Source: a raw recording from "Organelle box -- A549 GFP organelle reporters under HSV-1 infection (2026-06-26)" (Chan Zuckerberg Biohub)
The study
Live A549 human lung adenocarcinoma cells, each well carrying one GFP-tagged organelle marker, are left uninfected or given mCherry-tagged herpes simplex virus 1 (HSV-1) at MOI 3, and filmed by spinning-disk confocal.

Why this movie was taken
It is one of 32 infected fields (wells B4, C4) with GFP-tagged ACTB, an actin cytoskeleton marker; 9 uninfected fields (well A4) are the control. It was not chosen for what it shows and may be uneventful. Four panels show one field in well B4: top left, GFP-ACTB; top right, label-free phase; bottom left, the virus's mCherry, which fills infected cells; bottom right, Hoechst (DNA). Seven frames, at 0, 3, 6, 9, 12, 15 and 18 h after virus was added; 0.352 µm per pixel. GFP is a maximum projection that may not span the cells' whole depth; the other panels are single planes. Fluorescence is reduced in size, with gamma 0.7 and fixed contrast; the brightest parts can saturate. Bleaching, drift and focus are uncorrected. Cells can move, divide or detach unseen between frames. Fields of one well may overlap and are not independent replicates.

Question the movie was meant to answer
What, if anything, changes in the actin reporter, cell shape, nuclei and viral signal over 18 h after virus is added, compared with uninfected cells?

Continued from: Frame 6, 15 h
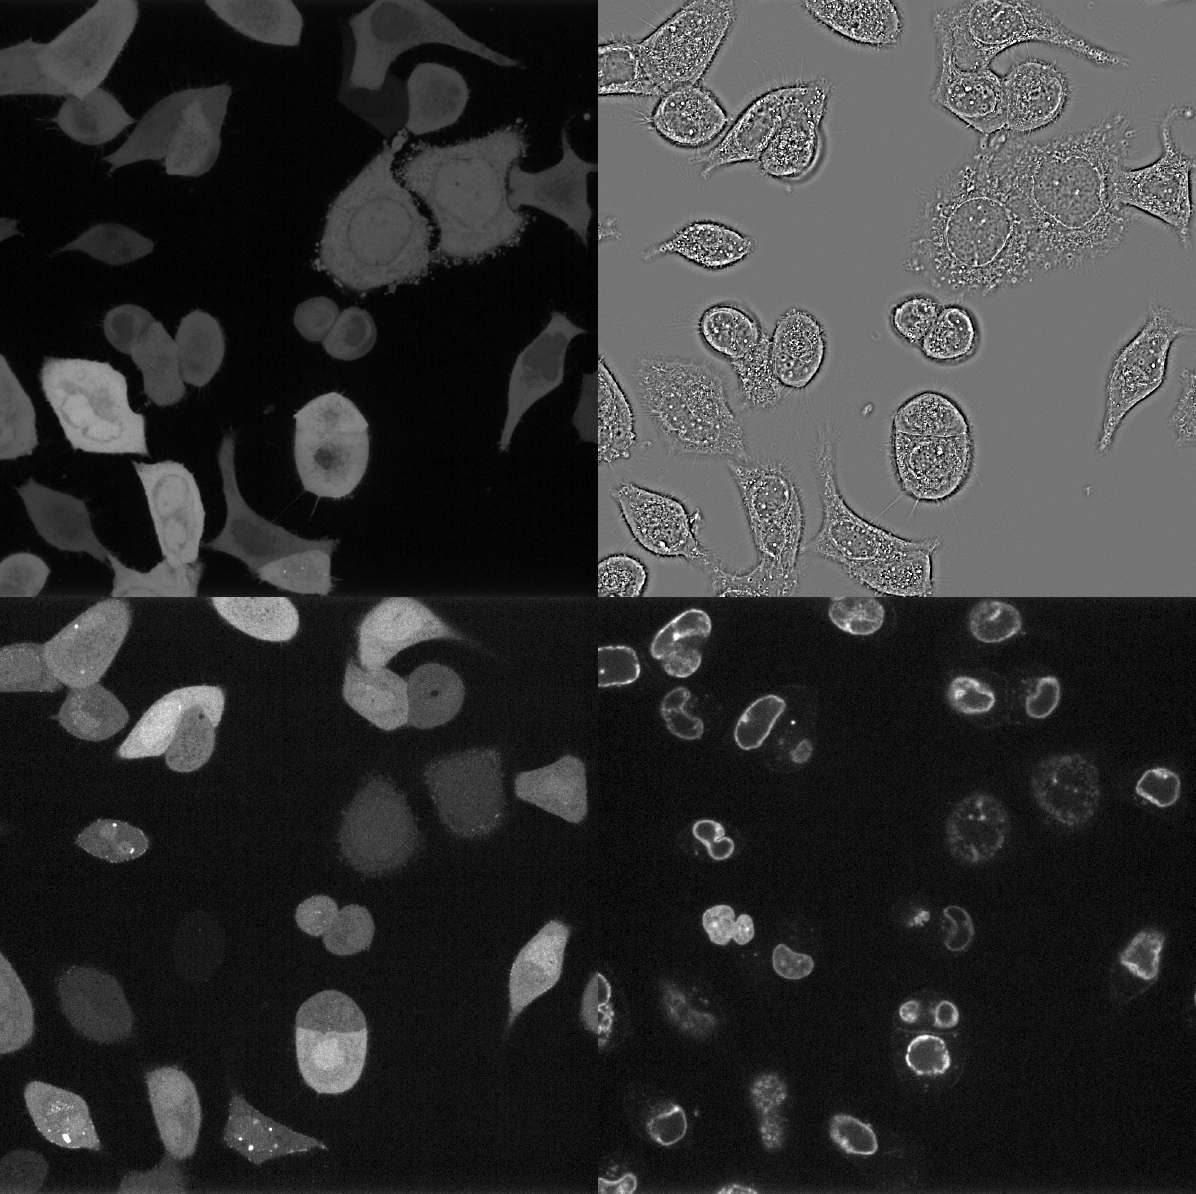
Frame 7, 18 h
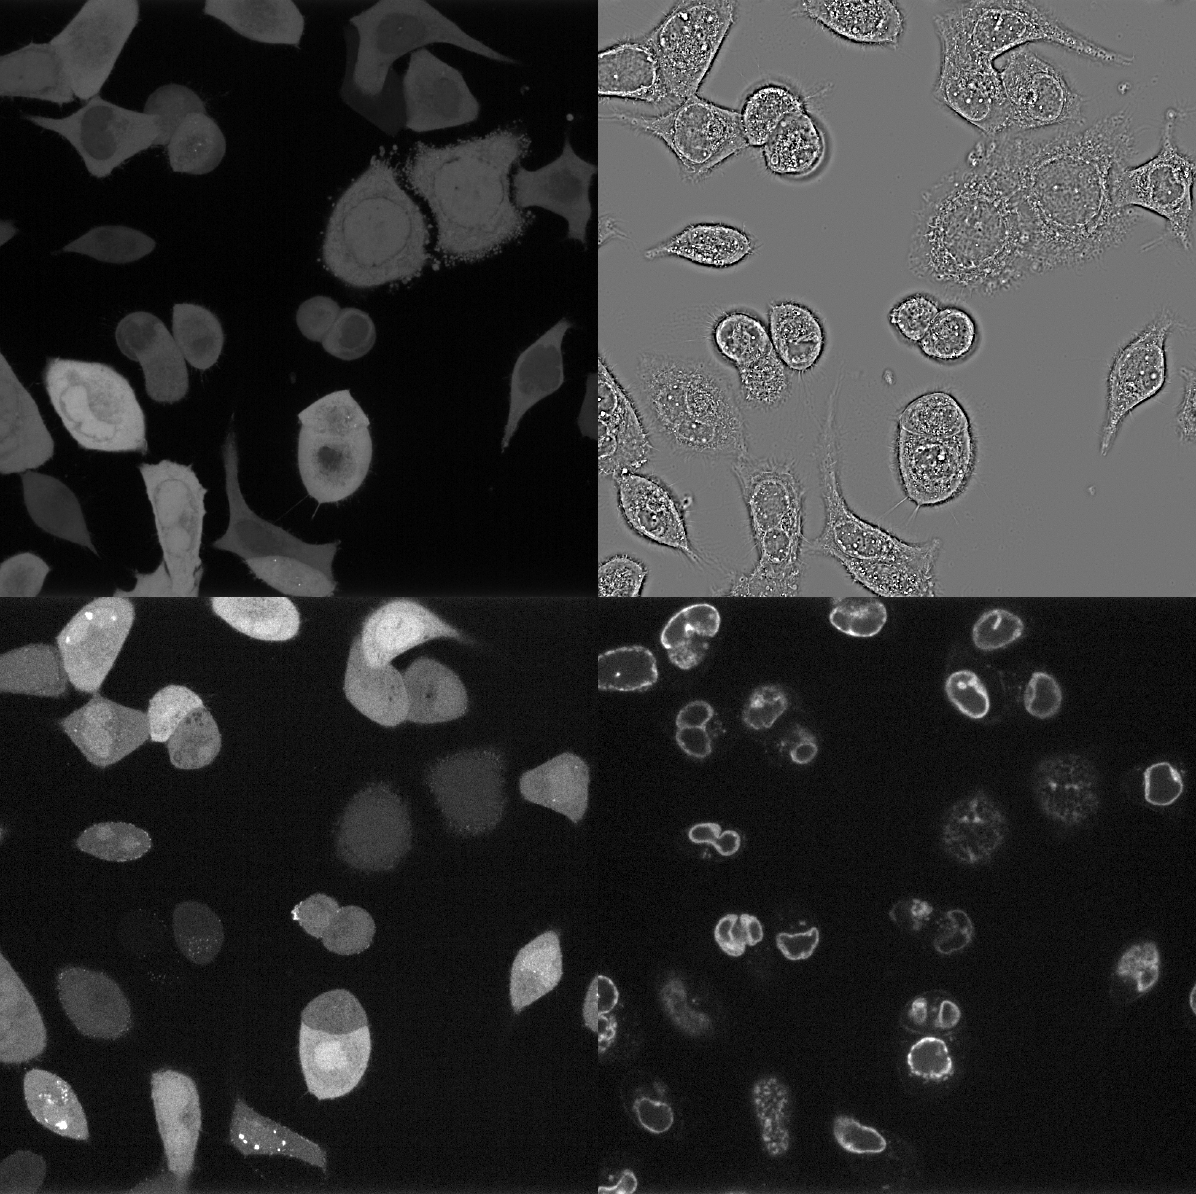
The last cluster is now entering infection, so the 12 h alternative that its cells were uninfected no longer holds for at least two. Its right cell has clear mCherry and a marginal chromatin rim; the lobed-nucleus cell has only faint mCherry, yet its lobes now enclose dark interiors. This fits replication compartments forming before much mCherry accumulates. Puncta in the right cell and over its lower neighbour could be viral assemblies or particles shed by other cells.

Infected cells keep remodelling in both directions. In the upper left, a round positive cell spreads and sends out tapered processes, with mCherry concentrated over its rimmed nuclear lobes, while its elongated, brighter neighbour rounds up. Another round positive cell, upper right, also spreads. Adhesion and contractility therefore remain adjustable.

The large flat pair keeps low mCherry that is no longer rising, little nuclear–cytoplasmic GFP contrast and speckled DNA without clear rims; its cause is unresolved. GFP-ACTB shows no stress fibres. Across the field nuclei remain less GFP-poor than at 0 h, which uninfected fields do not show, but cell thickness probably accounts for much of it. Uninfected cells end this period flat, more crowded and still dividing, so the contracted state belongs to the infected wells even though it does not track mCherry cell by cell.

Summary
A549 cells hold their shape through a balance of actomyosin contraction, adhesion and spreading, while HSV-1 takes over the nucleus for transcription, DNA replication and capsid assembly. At 0 h cells were mostly spread, GFP-ACTB was largely diffuse and nuclei were uneven. By 3–6 h many had pulled in their margins, some before detectable mCherry, and the area covered by cells fell by about a third. Viral expression began in one cell at 3 h, was clear in four at 6 h, spread through most by 9 h and almost all by 12 h. The last cluster began to follow at 15–18 h.

Chromatin moved to nuclear rims in many cells, probably displaced by growing viral replication compartments. Rims sometimes preceded detectable mCherry. Cells then diverged: some round cells respread from 9 h onward, while an elongated positive cell rounded at 18 h, so infected cells could still adjust their adhesion and contraction. In the large flat pair, GFP-ACTB entered one nucleus by 12 h and the other by 15 h. No stress fibres appeared in the sampled depth.

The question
Compared with three uninfected fields, four things differ. Viral mCherry rises (3–18 h) and is absent from the controls. Marginal chromatin becomes common: by a strict measure about a third of nuclei have bright rims at 12–18 h, and none do in the controls at any time. Cells contract and round between 0 and 6 h, as in two other infected fields, whereas uninfected cells stay flat, cover more area and round mainly to divide; mitotic figures recur in the controls and none is seen here. The contraction is therefore associated with the infected wells, but it starts before mCherry and neither tracks it cell by cell nor stays fixed (compare 6, 9 and 18 h), so how HSV-1 would cause it is not shown.

GFP-ACTB does change in a shared way: the median nuclear-to-cytoplasmic ratio goes from about 0.56 at 0 h to 0.83–0.93 from 3 h onward, against about 0.5–0.6 in the controls. It coincides with rounding, so cytoplasm stacked over nuclei in thicker cells is probably the main cause; the flat pair is the exception. Perinuclear GFP dims about as much in the controls, so bleaching or focus may account for the general dimming. Hoechst was already rim-weighted in the small pair at 0 h. Infected and control fields come from different wells, and fields of one well are not independent.

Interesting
1. In the flat pair, nuclear GFP-ACTB rises about 1.7- to 1.9-fold within one interval to match the cytoplasm, the nuclei swell, margins bead and mCherry stops rising at a low level (9–18 h). The cells stay flat and keep a visible nuclear outline, so entry through a leaky envelope is more likely than overlying cytoplasm; slow death or stalled infection could underlie it. The change is clear, its cause uncertain. Test with z-stacks, a nuclear-import reporter, a viability dye and ICP8 staining.

2. In the stacked pair's lower cell, mCherry is enriched inside the chromatin rim where GFP-ACTB is poor, already at 9 h and plainly from 12 to 18 h. The replication compartment may retain the viral product while excluding actin. I am fairly confident of the pattern, less of its meaning. Test with confocal stacks, ICP8 staining and photobleaching recovery of both proteins.

3. Chromatin change and mCherry uncouple: the lobed nucleus gains dark interiors with faint mCherry, while a lower strong GFP-ACTB cell has clear mCherry but grainy DNA without a clear rim (18 h). Reporter timing may vary, or high GFP-ACTB may alter replication; focus could contribute. Confidence is moderate. Test with viral-DNA labelling, replication inhibitors and sorting cells by GFP level.

